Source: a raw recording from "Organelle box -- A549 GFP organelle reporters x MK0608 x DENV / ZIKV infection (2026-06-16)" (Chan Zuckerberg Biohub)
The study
Live A549 human lung adenocarcinoma cells carry one GFP organelle marker and one mCherry virus reporter per well. Wells combine dengue, Zika or no infection with MK-0608, which blocks viral genome replication, or its solvent DMSO. The collection records organelles and reporter together across these conditions.

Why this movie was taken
It is one of nine fields of the uninfected DMSO control for this marker; nobody selected it for an event, and fields of one well may overlap. Top left: GFP-tagged G3BP1, a marker for stress granules, as a maximum projection that may not span the cells' whole depth. Top right: label-free phase, one plane. Bottom left: mCherry reporter pAL40, a dengue infection sensor; from general knowledge, such sensors sit in the endoplasmic reticulum and enter the nucleus once cut by the viral protease. Bottom right: merge, GFP green, mCherry magenta. Spinning-disk confocal; 0.353 µm per pixel; four frames at 0, 6, 12 and 18 h after the first, so events between frames are unseen. Fluorescence is shown with gamma 0.7 and fixed contrast; bright parts can saturate. Bleaching, drift and focus are uncorrected.

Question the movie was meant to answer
Without virus or drug, how are G3BP1 and the sensor distributed in the cells, and does either change over 18 h?

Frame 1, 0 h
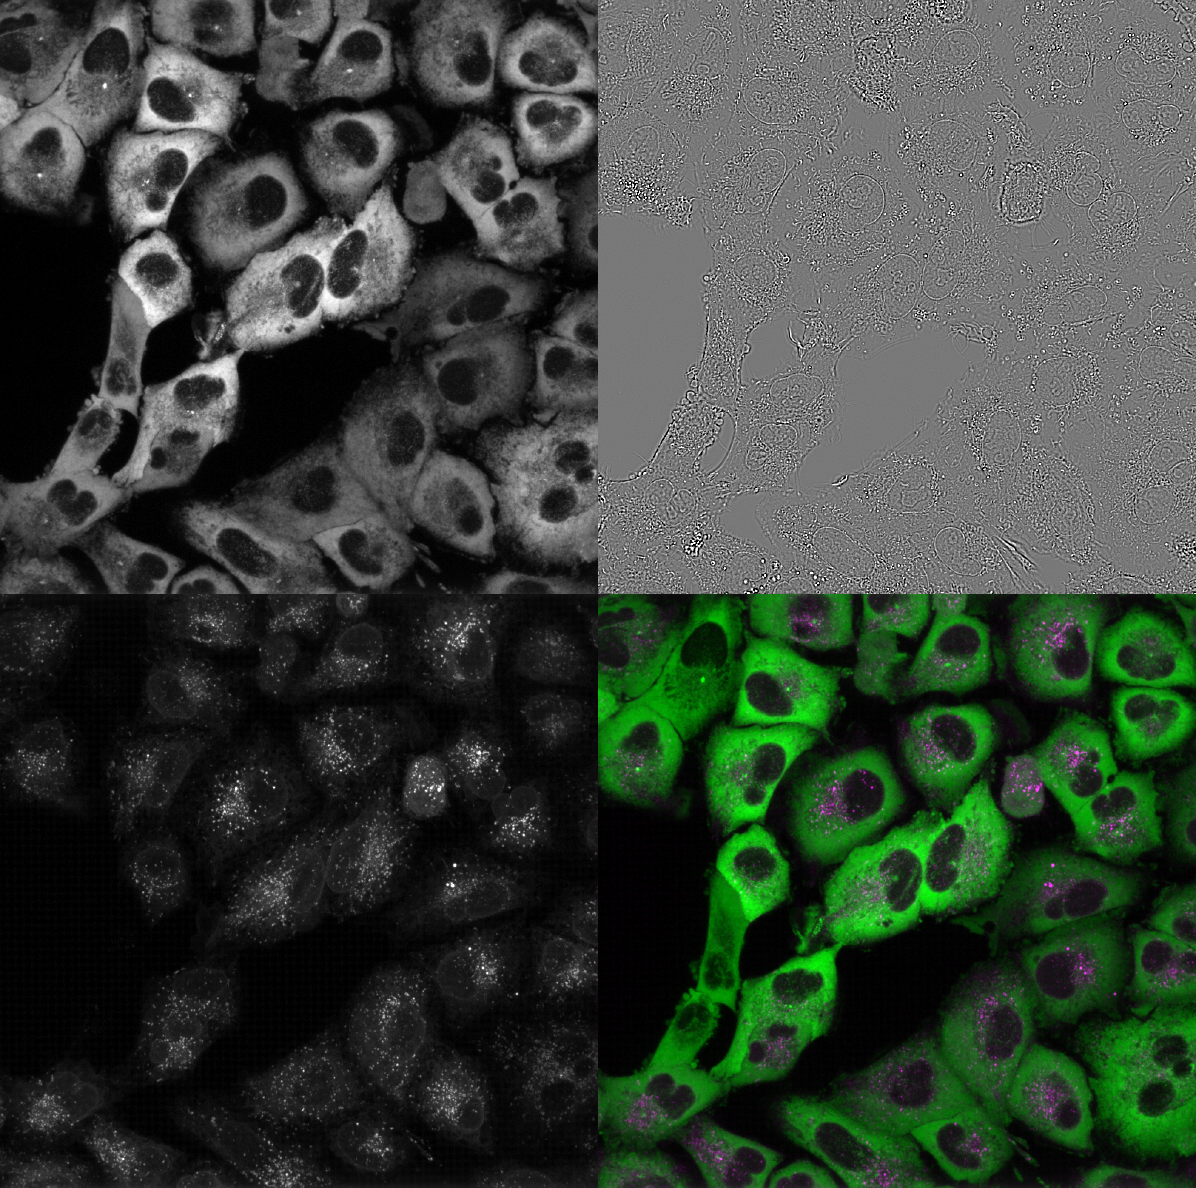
These A549 lung epithelial cells are unstressed in the sense G3BP1 can report: the protein is spread through the cytoplasm and largely kept out of the nuclei. G3BP1 binds RNA, and in other work it promotes stress granules when mRNAs are released from polysomes [PMC10824102]. Here only scattered isolated foci appear, often one beside the nucleus, which could be minor granules or some other G3BP1-rich structure. Brightness differs severalfold between neighbours, probably reflecting unequal transgene expression.

The sensor appears to be uncut. Most nuclei hold only a faint mCherry haze, typically about 0.7 of the level just outside them, while a weak cytoplasmic haze and some nuclear rims fit ER membrane. Much of its signal, however, sits in puncta clustered near the nucleus, probably lysosomes, where mCherry is known to keep fluorescing and can be cleaved from its fusion partner [PMC3931630], though no lysosome marker tests this.

The cells form a patchy sheet with open gaps, and several have lobed or multiple nuclei, suggesting past division errors. One small, rounded cell, about 15 by 20 µm, has weak G3BP1, strong diffuse mCherry and no distinguishable nucleus. It could be rounding up to divide, loosely attached or dying, so its signal is not evidence of cleavage. With neither virus nor drug, the experiment asks whether growth, crowding and imaging alone shift either protein over 18 h.

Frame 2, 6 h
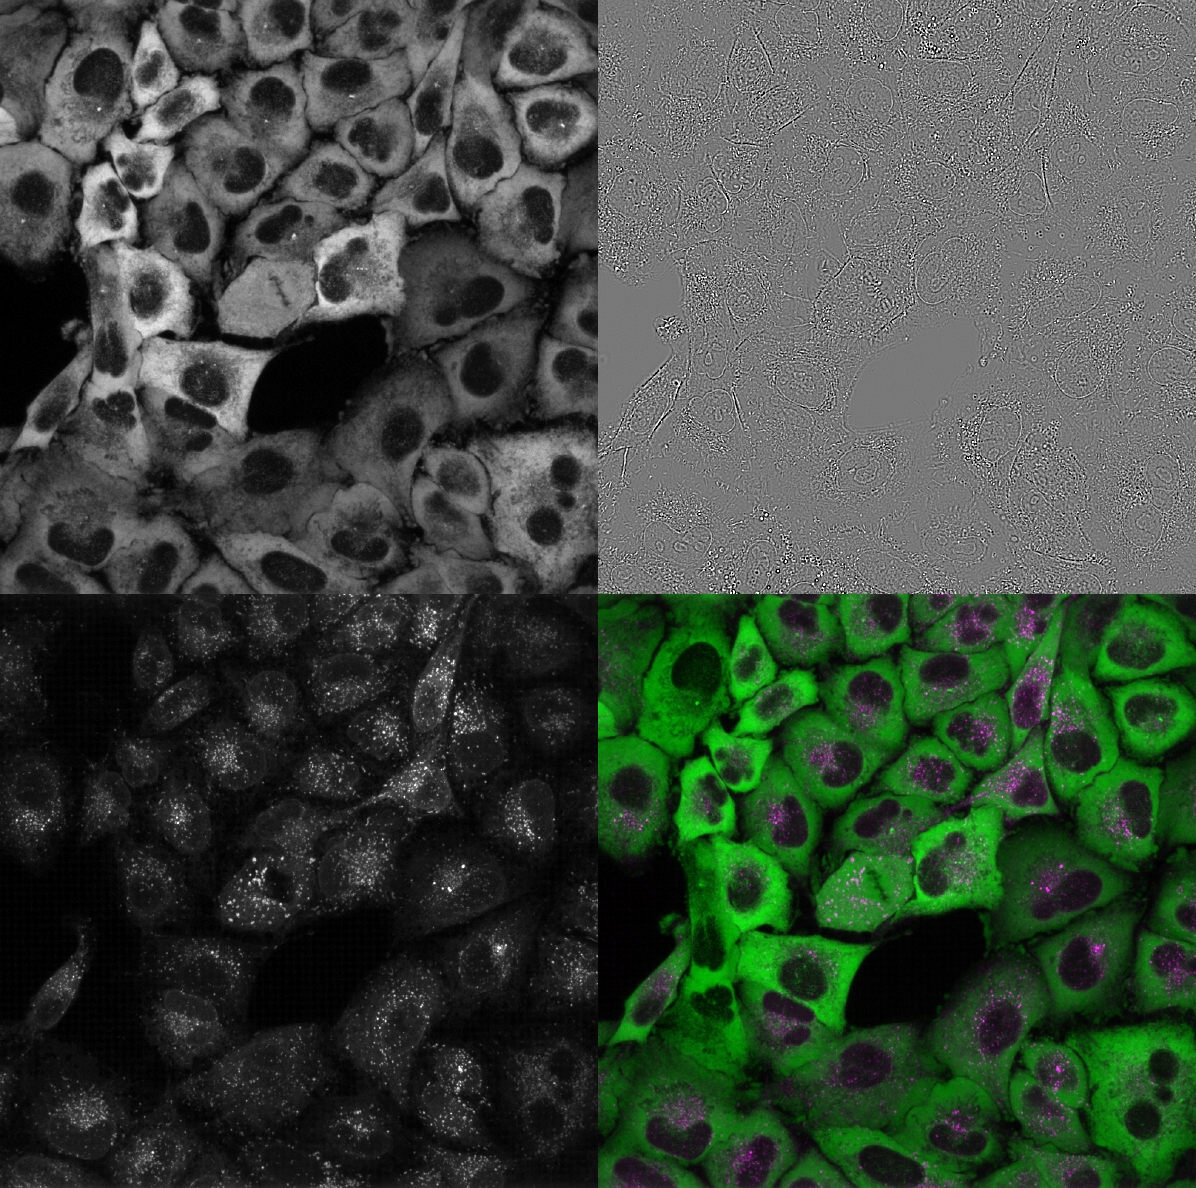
The sheet is proliferating and closing its gaps, with no sign of a stress response: the open area at left has shrunk within the field from about 3,100 to 1,200 µm² and the central gap from about 2,300 to 1,200 µm². One cell, probably from the bright central pair, is in metaphase: its nuclear envelope is gone, so G3BP1 fills the whole cell except a darker bar, the aligned chromosomes. Its mCherry puncta are scattered but kept out of the middle, as expected if the spindle excludes organelles. Elsewhere, two pairs of small cells, bright in G3BP1 at upper left, and a dimmer pair at lower right stand where larger single cells had been, so they are probably daughters of unseen divisions.

The compact, sensor-rich cell is gone from its spot, and two narrow cells with similarly raised diffuse mCherry lie nearby. They could be its daughters. However, a third narrow cell with the same haze has appeared in the left gap, where no such cell stood, so loosely attached or migrating cells settling into the sheet would also fit.

G3BP1 stays diffuse in interphase cytoplasm with only isolated foci, and the sensor shows no clear nuclear accumulation. Division thus redistributes both signals without stress granules or infection.

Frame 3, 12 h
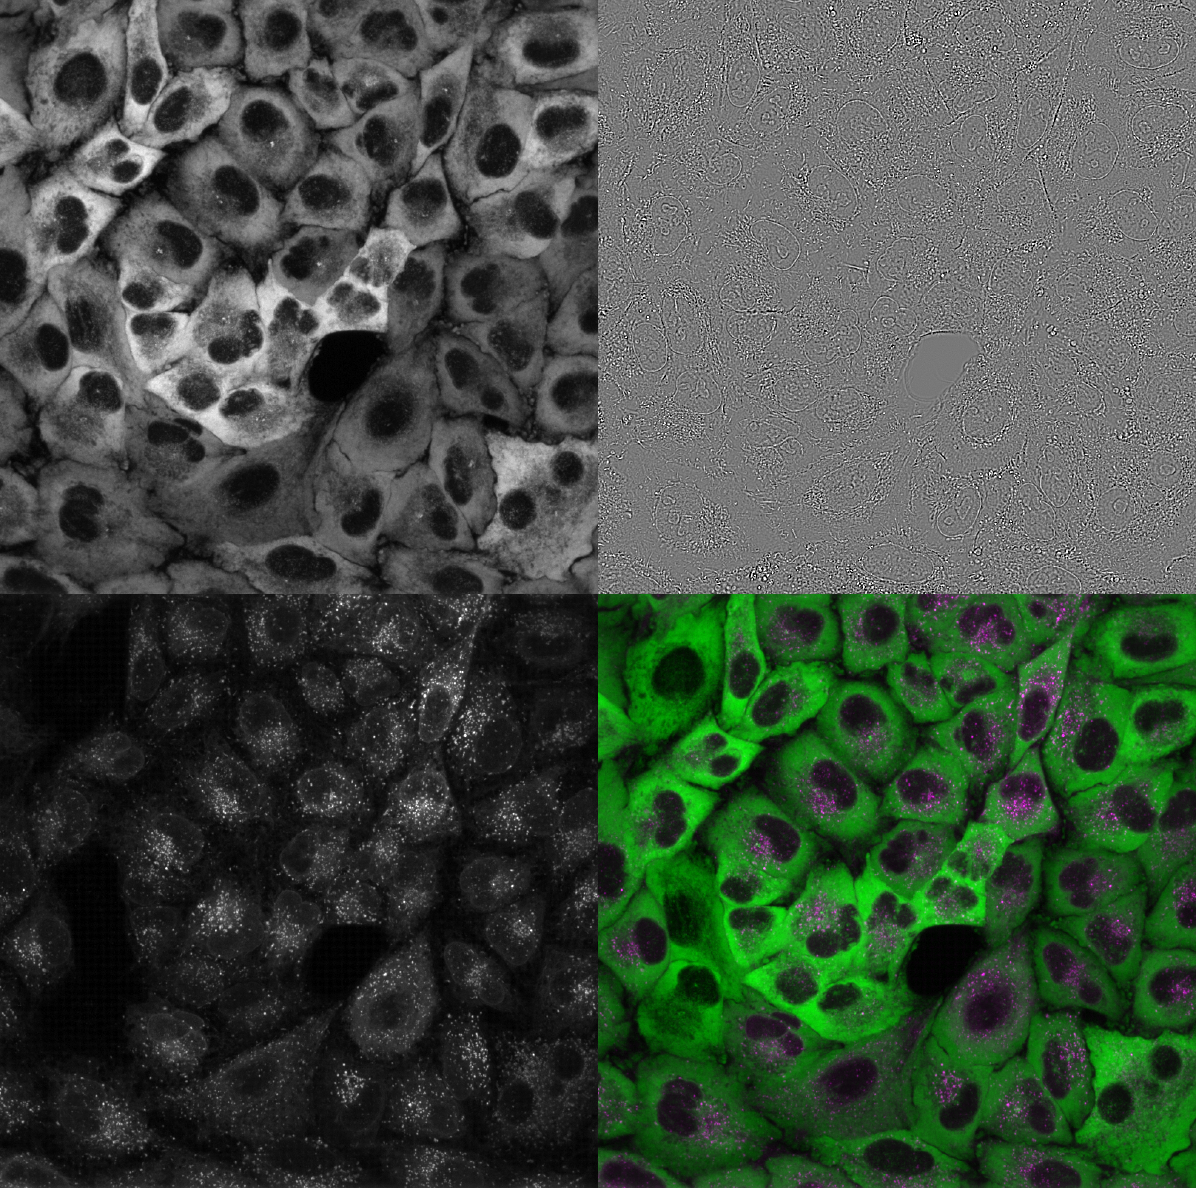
The sheet keeps proliferating and has nearly become confluent. The group of G3BP1-bright cells around the central gap has grown from about four, including the metaphase cell, to about eight smaller ones. Three tight pairs now sit where single bright cells had been, and two neighbours rich in mCherry puncta are probably the metaphase cell's daughters; its anaphase was unseen. Similar brightness within the group fits daughters inheriting their mother's G3BP1 pool. Another likely pair has appeared near the top.

The left gap is now covered and the central one is much smaller, probably through both cell addition and spreading. The left area stays dark in mCherry although G3BP1 shows cells there, so those cells carry little sensor. At lower right, a binucleate cell persists undivided.

G3BP1 remains diffuse and largely excluded from nuclei, with only isolated foci, so this crowding has not induced stress granules. Sensor puncta still cluster beside dark nuclei, giving no sign of cleavage.

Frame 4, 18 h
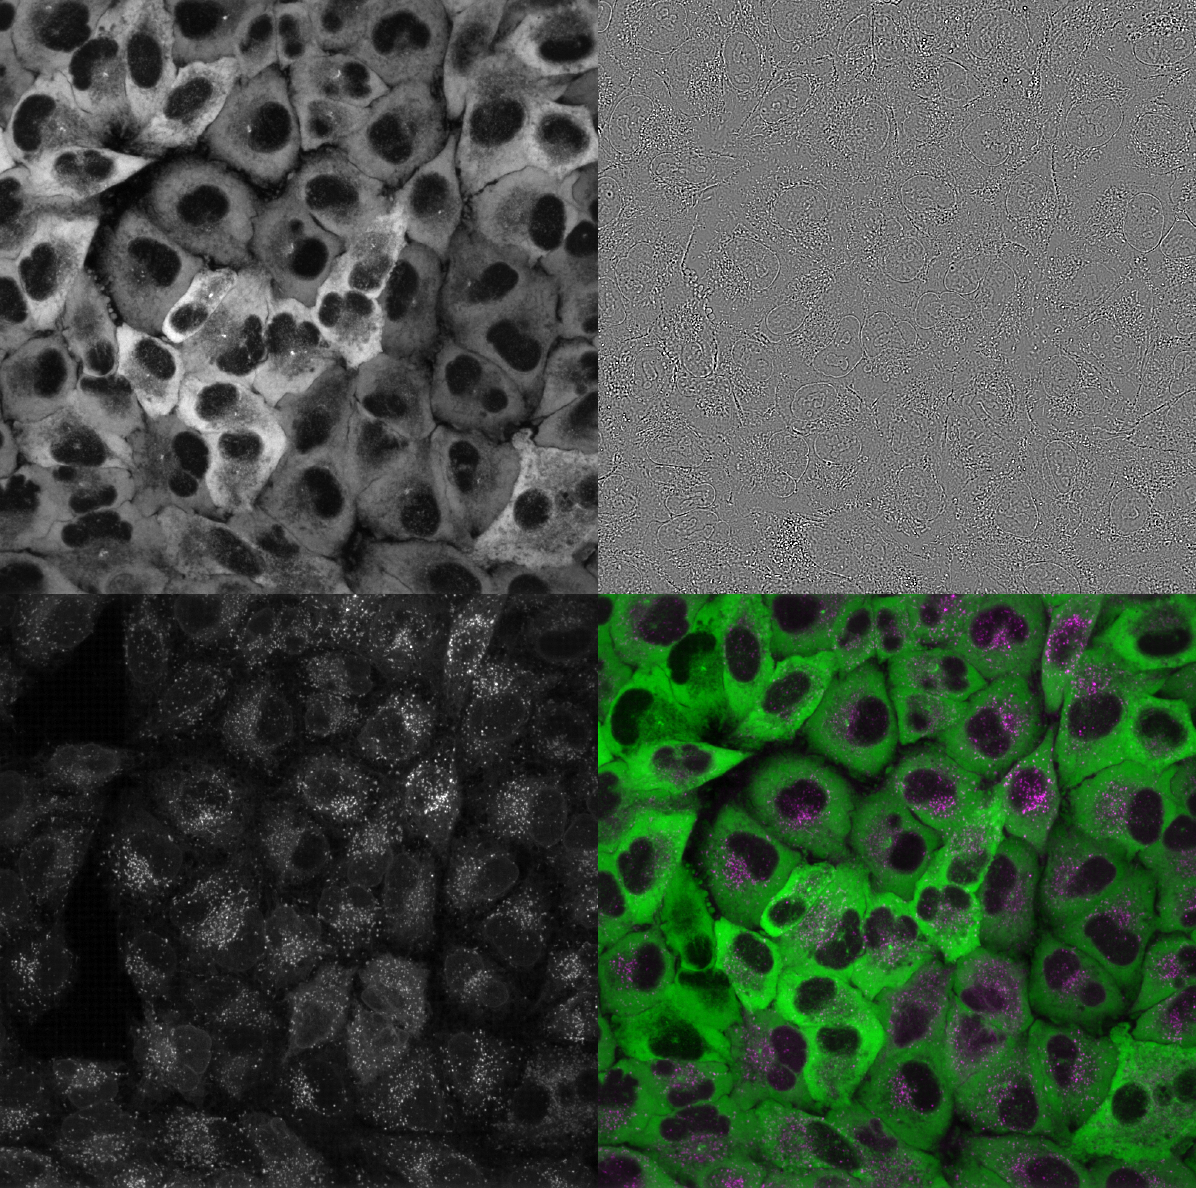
The epithelial sheet is now confluent at its centre. Cells have spread or crawled into the last gap, and the G3BP1-bright group has shifted and reshaped while staying at about eight, so its recent burst of division has paused. Division goes on elsewhere. At upper left, two cells lacking detectable sensor stand where one such cell was, probably daughters that inherited the low expression. Narrow neighbours near the top and two closely apposed cells at lower left also replace single cells. Below the former gap, two cells rich in diffuse mCherry meet where one large hazy cell had been, probably another division; a third hazy cell beside them may be its earlier neighbour. Between the left cells and the centre, a dim seam has widened, with beads along one edge that may be retraction fibres, so contacts are still being remodelled.

G3BP1 remains cytoplasmic with only scattered foci. Nuclear mCherry is typically about two thirds of the level just outside, and the few nuclei that match or exceed their thin surroundings do so by only about a fifth, which out-of-focus haze or the nuclear rim could explain. Over 18 h, growth and crowding redistribute both proteins with the cells, without widespread stress granules or evident sensor cleavage at the four times sampled, giving a baseline for the infected wells.

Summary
Uninfected A549 cells proliferated and closed their sheet while G3BP1 and the sensor kept their usual compartments. At 0 h the sheet had two large gaps. G3BP1 filled the cytoplasm, spared the nuclei and formed only isolated foci, which fits dispersed RNA-binding protein in cells without stress-induced condensation. The sensor formed a faint cytoplasmic haze, some nuclear rims and perinuclear puncta, as expected of uncut, ER-anchored protein plus probable lysosomal remnants.

By 6 h a metaphase cell showed that nuclear envelope breakdown lets G3BP1 spread around the chromosomes, and probable daughter pairs had appeared. By 12 h the left gap was covered, the central gap had shrunk from about 2,300 µm² at the start to about 400, and the G3BP1-bright group beside it had grown from about four cells to eight. By 18 h the central gap had closed and probable divisions continued elsewhere, while a dim seam had widened between neighbours. Daughters probably inherited their mothers' protein pools, so similarly bright cells sat together.

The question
G3BP1 is diffuse in the cytoplasm and low in nuclei, with scattered foci; the sensor is cytoplasmic and punctate, its nuclear haze typically about 0.7 of the level just outside at every time, with a few nuclei slightly above it. Neither pattern changes fundamentally over 18 h. For comparison, in one dengue-infected, solvent-treated field of this collection the ratio rises to about 3 by 18 h and several cells hold clusters of bright G3BP1 granules. The mitotic cell at 6 h is a brief exception, and crowding at 12 and 18 h brings no widespread stress granules. The movie answers clearly for these four times in this field, but only partly overall: granules that assembled and dissolved between frames would be missed, and small foci are unidentified. Perinuclear sensor haze ends somewhat brighter here but not in another field of the same well, so it is not a reliable trend, and bleaching and focus are uncorrected. Cells without detectable sensor cannot report cleavage.

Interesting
First, sensor puncta cluster beside nuclei in most cells at every time, and scatter in the one metaphase cell. They could be lysosomes holding mCherry after ER turnover, or sensor aggregates. Cells without sensor haze lack them, which argues against autofluorescence, and in the dengue-infected field puncta remain while the haze moves into nuclei, so they are probably not releasable sensor. The clustering is certain, its identity is not; LysoTracker or LAMP1 staining, with bafilomycin treatment, would separate these.

Second, some cells express G3BP1 but no visible sensor, including one at upper left at 0 h and its two probable daughters at 18 h. The transgene may be silenced or missing, which would hide infections. I am confident of the weak signal but not its cause; sorting these cells, then genomic PCR and infection with viral antigen staining, would test it.

Third, many nuclei are lobed or multiple, and a large cell at lower right with two big nuclei and a small one between them stays undivided in all four frames, though the field edge cuts it at 18 h. Failed cytokinesis and a later arrest could explain it, but 18 h is too short to show arrest. Denser imaging with a histone marker and FUCCI, plus p21 staining, would tell.

